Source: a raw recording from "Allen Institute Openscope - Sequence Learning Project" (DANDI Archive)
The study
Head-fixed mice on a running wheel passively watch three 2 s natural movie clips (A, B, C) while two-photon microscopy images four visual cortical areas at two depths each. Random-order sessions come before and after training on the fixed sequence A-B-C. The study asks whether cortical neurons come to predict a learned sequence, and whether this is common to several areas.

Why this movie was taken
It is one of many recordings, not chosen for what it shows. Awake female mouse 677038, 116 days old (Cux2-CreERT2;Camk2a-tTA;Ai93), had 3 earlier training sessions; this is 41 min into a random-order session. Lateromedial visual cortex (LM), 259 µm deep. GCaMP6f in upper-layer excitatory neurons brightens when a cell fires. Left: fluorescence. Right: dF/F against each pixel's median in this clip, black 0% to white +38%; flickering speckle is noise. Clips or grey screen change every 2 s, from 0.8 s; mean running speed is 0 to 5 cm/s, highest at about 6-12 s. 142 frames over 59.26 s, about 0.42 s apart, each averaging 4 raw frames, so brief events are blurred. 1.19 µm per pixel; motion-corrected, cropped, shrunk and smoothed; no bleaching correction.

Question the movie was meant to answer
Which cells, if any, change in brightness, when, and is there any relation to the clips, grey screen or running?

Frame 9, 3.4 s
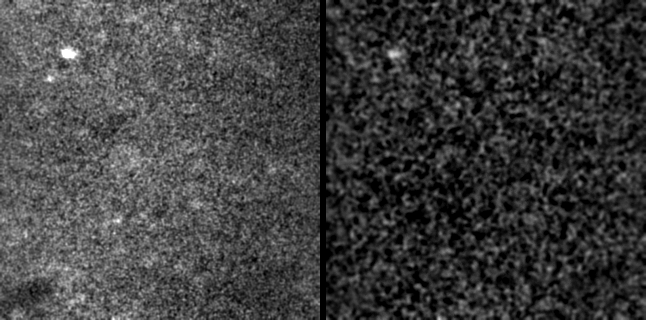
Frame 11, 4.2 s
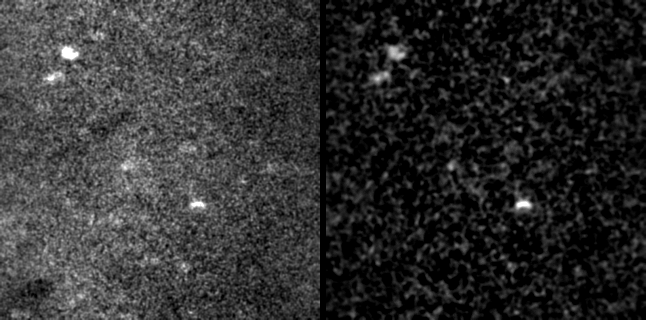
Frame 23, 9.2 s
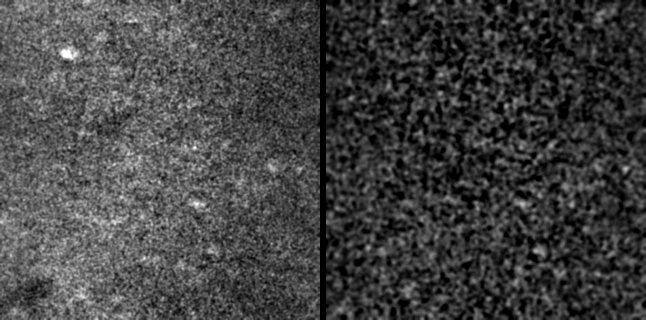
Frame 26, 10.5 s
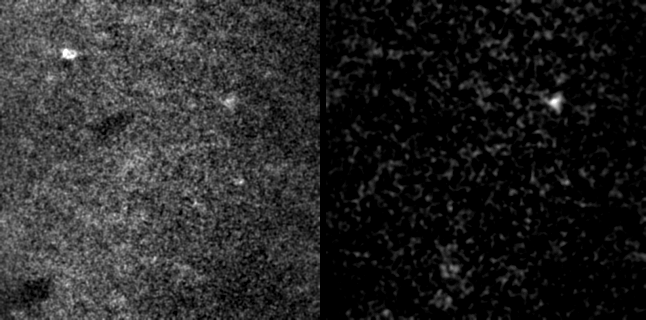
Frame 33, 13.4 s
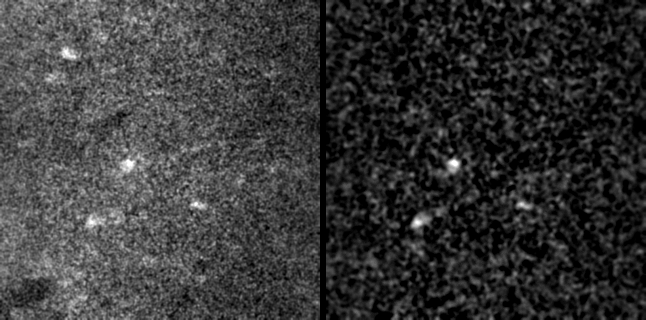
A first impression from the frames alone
Every clip B in the minute recruits at least one cell late, though no single cell does so reliably. Seen, using frames and notes together: cells newly rise about 1.3 to 1.7 s into all seven clip Bs that begin in view (4.2, 10.5, 16.4, 22.3, 42.4, 44.1 to 44.6 and 58.4 s). The partial first B adds the bright cell at 0.4 s, about 1.6 s into that clip. The members change: off-centre with left-of-centre cell at 4.2 and 16.4 s, an upper-right cell at 10.5 s, the left-of-centre cell alone at 22.3 s, and the bright cell with another right-side cell at 58.4 s. The notes judge cells one at a time and call their responses unreliable. Inference: a late B feature may be encoded by the population, with a different subset crossing GCaMP threshold on each trial. The window was chosen after looking. Stray light also falls late in B, which makes weak cells easier to see.

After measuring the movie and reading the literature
Few, unreliable cells fire late in clip B
In 8 of 8 showings of clip B in this minute, at least one visual-cortex cell lit up near the clip's end, but the 8-of-8 count depends on exact timing, failed to repeat significantly in two other sessions of the same cells, and needs no coordination between cells.

Neurons in mouse visual cortex answer natural movies sparsely: a cell may fire at one moment of a clip and skip it on most repeats. The first reader saw that late in every clip B some cell lit up, with changing members, and suggested a population code.

The decisive test, all B presentations of the session, could not be run. In this minute the observation is there: at z>5, 8 of 8 Bs contain a new onset 1.2 to 1.8 s into the clip, against 6/8 for A, 4/8 for C and 2/6 for grey, and the sign-inverted movie gives no false events. But it is fragile. Shifting the clock by half a frame leaves 6/8 and no significance after correction, and each frame averages 0.42 s. Corrected for the choice of window, 'every B' is p 0.16-0.26; the higher rate is p 0.019-0.087. The excess does survive dropping the first, running-rich 15 s.

Artefacts do not explain it. Injected transients are no easier to detect in late B, and residual lateral motion is no larger.

The changing membership needs no special code. Two cells supply three onsets each, and without them the excess is not significant; a selection-matched control leaves a marginal residue at the lower threshold only (p 0.04; 0.27 at z>6). Independent shuffling still covers 7.29 of 8 Bs, though that test has little power. Per-trial counts are not evened out, and members recur more than random draws, as weakly tuned cells would. The left-of-centre cell fires as strongly in mid C.

Of five other movies, one repeats it. Two sessions of the same LM field do not show it significantly (8/10 Bs, p=0.15; 4/10, p=0.47), nor do LM and PM of two other mice. In V1 of one mouse with no training on record, 5 of 5 Bs carry a late burst, 7.3 onsets per frame against 2.54 overall, and 3 of 3 after running is excluded. This suggests that clip B holds a late drive, needs no sequence training, and shows that the test can find such an effect. It is one mouse and another area.

The dataset record has no such result, and no paper from it was found. The nearest known work, PMC7018721, shows images reliably represented in V1 while active cells change, almost independently, across trials; PMC8397750 shows stochastic, time-locked movie episodes whose rates shift over weeks. Only the setting is new.

Conclusion: seen, a late-B excess in one minute of LM; inferred, a weak late-B drive (about 60%), with chance a serious rival (33%); not supported, a coordinated rotating code. Cause untested.

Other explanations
1. Chance plus a window chosen after looking. About 33%. For: all-B coverage p 0.16-0.26, half-frame sensitivity, no significant repeat in the same field. Against: corrected rate p 0.019-0.087 and the V1 burst, though V1 in another mouse says little directly about LM here.

2. Stray light eases detection in late B. About 3%. With the full onset criterion, synthetic blobs (amplitude 120) are found at 0.65 in late B, against 0.80 late A, 0.75 late C, 0.70 late grey. Detection does fall with background (r about -0.8), so the concern is right in kind, but late B is not favoured.

3. A coordinated code guaranteeing a member per trial. About 2%. Per-trial counts are not significantly more even than independent shuffles in main (p 0.40, 0.22) and are more uneven in V1 (p 0.007, 0.003), the opposite of compensation.

4. Running or arousal. Contributes to the dense events at 6-12 s; the excess survives without them. In V1 the first B (14 cells) falls in running, so shared gain is likely there.

5. Motion. About 2%. Residual shift is at most 0.5 px and no larger in late B (0.11, 0.15 vs 0.11, 0.18 px). Axial jerks within one frame cannot be excluded for the two extra spots at 44.13 s, which lie in nearby rows; the off-centre cell stays bright in the next frame.

6. Processing. Averaging 4 raw frames blurs onset times by up to 0.42 s, enough to change the 8/8 count; shrinking, smoothing and dF/F scaling do not create the events, which are in the left panel. The one-minute excerpt (8 Bs) limits everything.

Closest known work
Nearest: PMC7018721 (opened, passages). Mouse V1, static natural images: a small number of responsive neurons reliably represent an image while the active pattern changes across trials; overlapping cells were active on different trials, with 'almost independent activity across trials'. Same: reliable coverage by independently varying cells. Different: V1, still images, many more cells and trials. Left as new: only the setting (LM, a 2 s clip, one moment).

PMC8397750 (opened, passages): V1, repeated natural movies; sparse, temporally precise but stochastic episodes, shared across neurons, with rates unstable across weeks. Same: time-locked, unreliable, session-variable responses. Different: area and scale.

PMC8397766 (abstract only): V1 movie responses drift across sessions.

PMC10619982 (abstract only): movie-fields, firing in particular movie segments.

None reports the LM late-B case.

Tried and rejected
- Stray-light detection bias: tested with injected transients, peak-only and with the full onset rule; late B not favoured. First injections (amplitudes 25-50) were too weak to inform.
- Compensation between cells: not found. The coverage shuffle is uninformative in V1 (always 5/5) and in the weakest LM movie (one event).
- Freely rotating members: not supported; members recur more than chance in main (p 0.03) and V1 (p 0.026, 0.003). My earlier wording that V1 used mostly different cells is narrowed: 8 of 27 members at z>6 recur.
- Stable late-B cells across days: same-mouse fields align by simple shifts (correlation 0.62, 0.83). The left-of-centre position fired on isolated Bs in each earlier session, on average earlier in the clip at 113 days; the off-centre position preferred C at 113 days and was silent at 109 days. Cell identity across days is inferred from position only.
- Left-of-centre as a pure B cell: rejected; it responds as strongly in mid C (4.6-5.9 vs 4.0).
- Pooled fixed-window test over the 5 other movies: p=0.006 at z>5, 0.029 at z>6, driven by V1; the two same-mouse movies give 0.22 and 0.49.
- PM movie: late clip A, not B, stands out (p 0.003-0.005, uncorrected).
- Not runnable: all B presentations of the session, spike deconvolution at the raw rate, clip content.

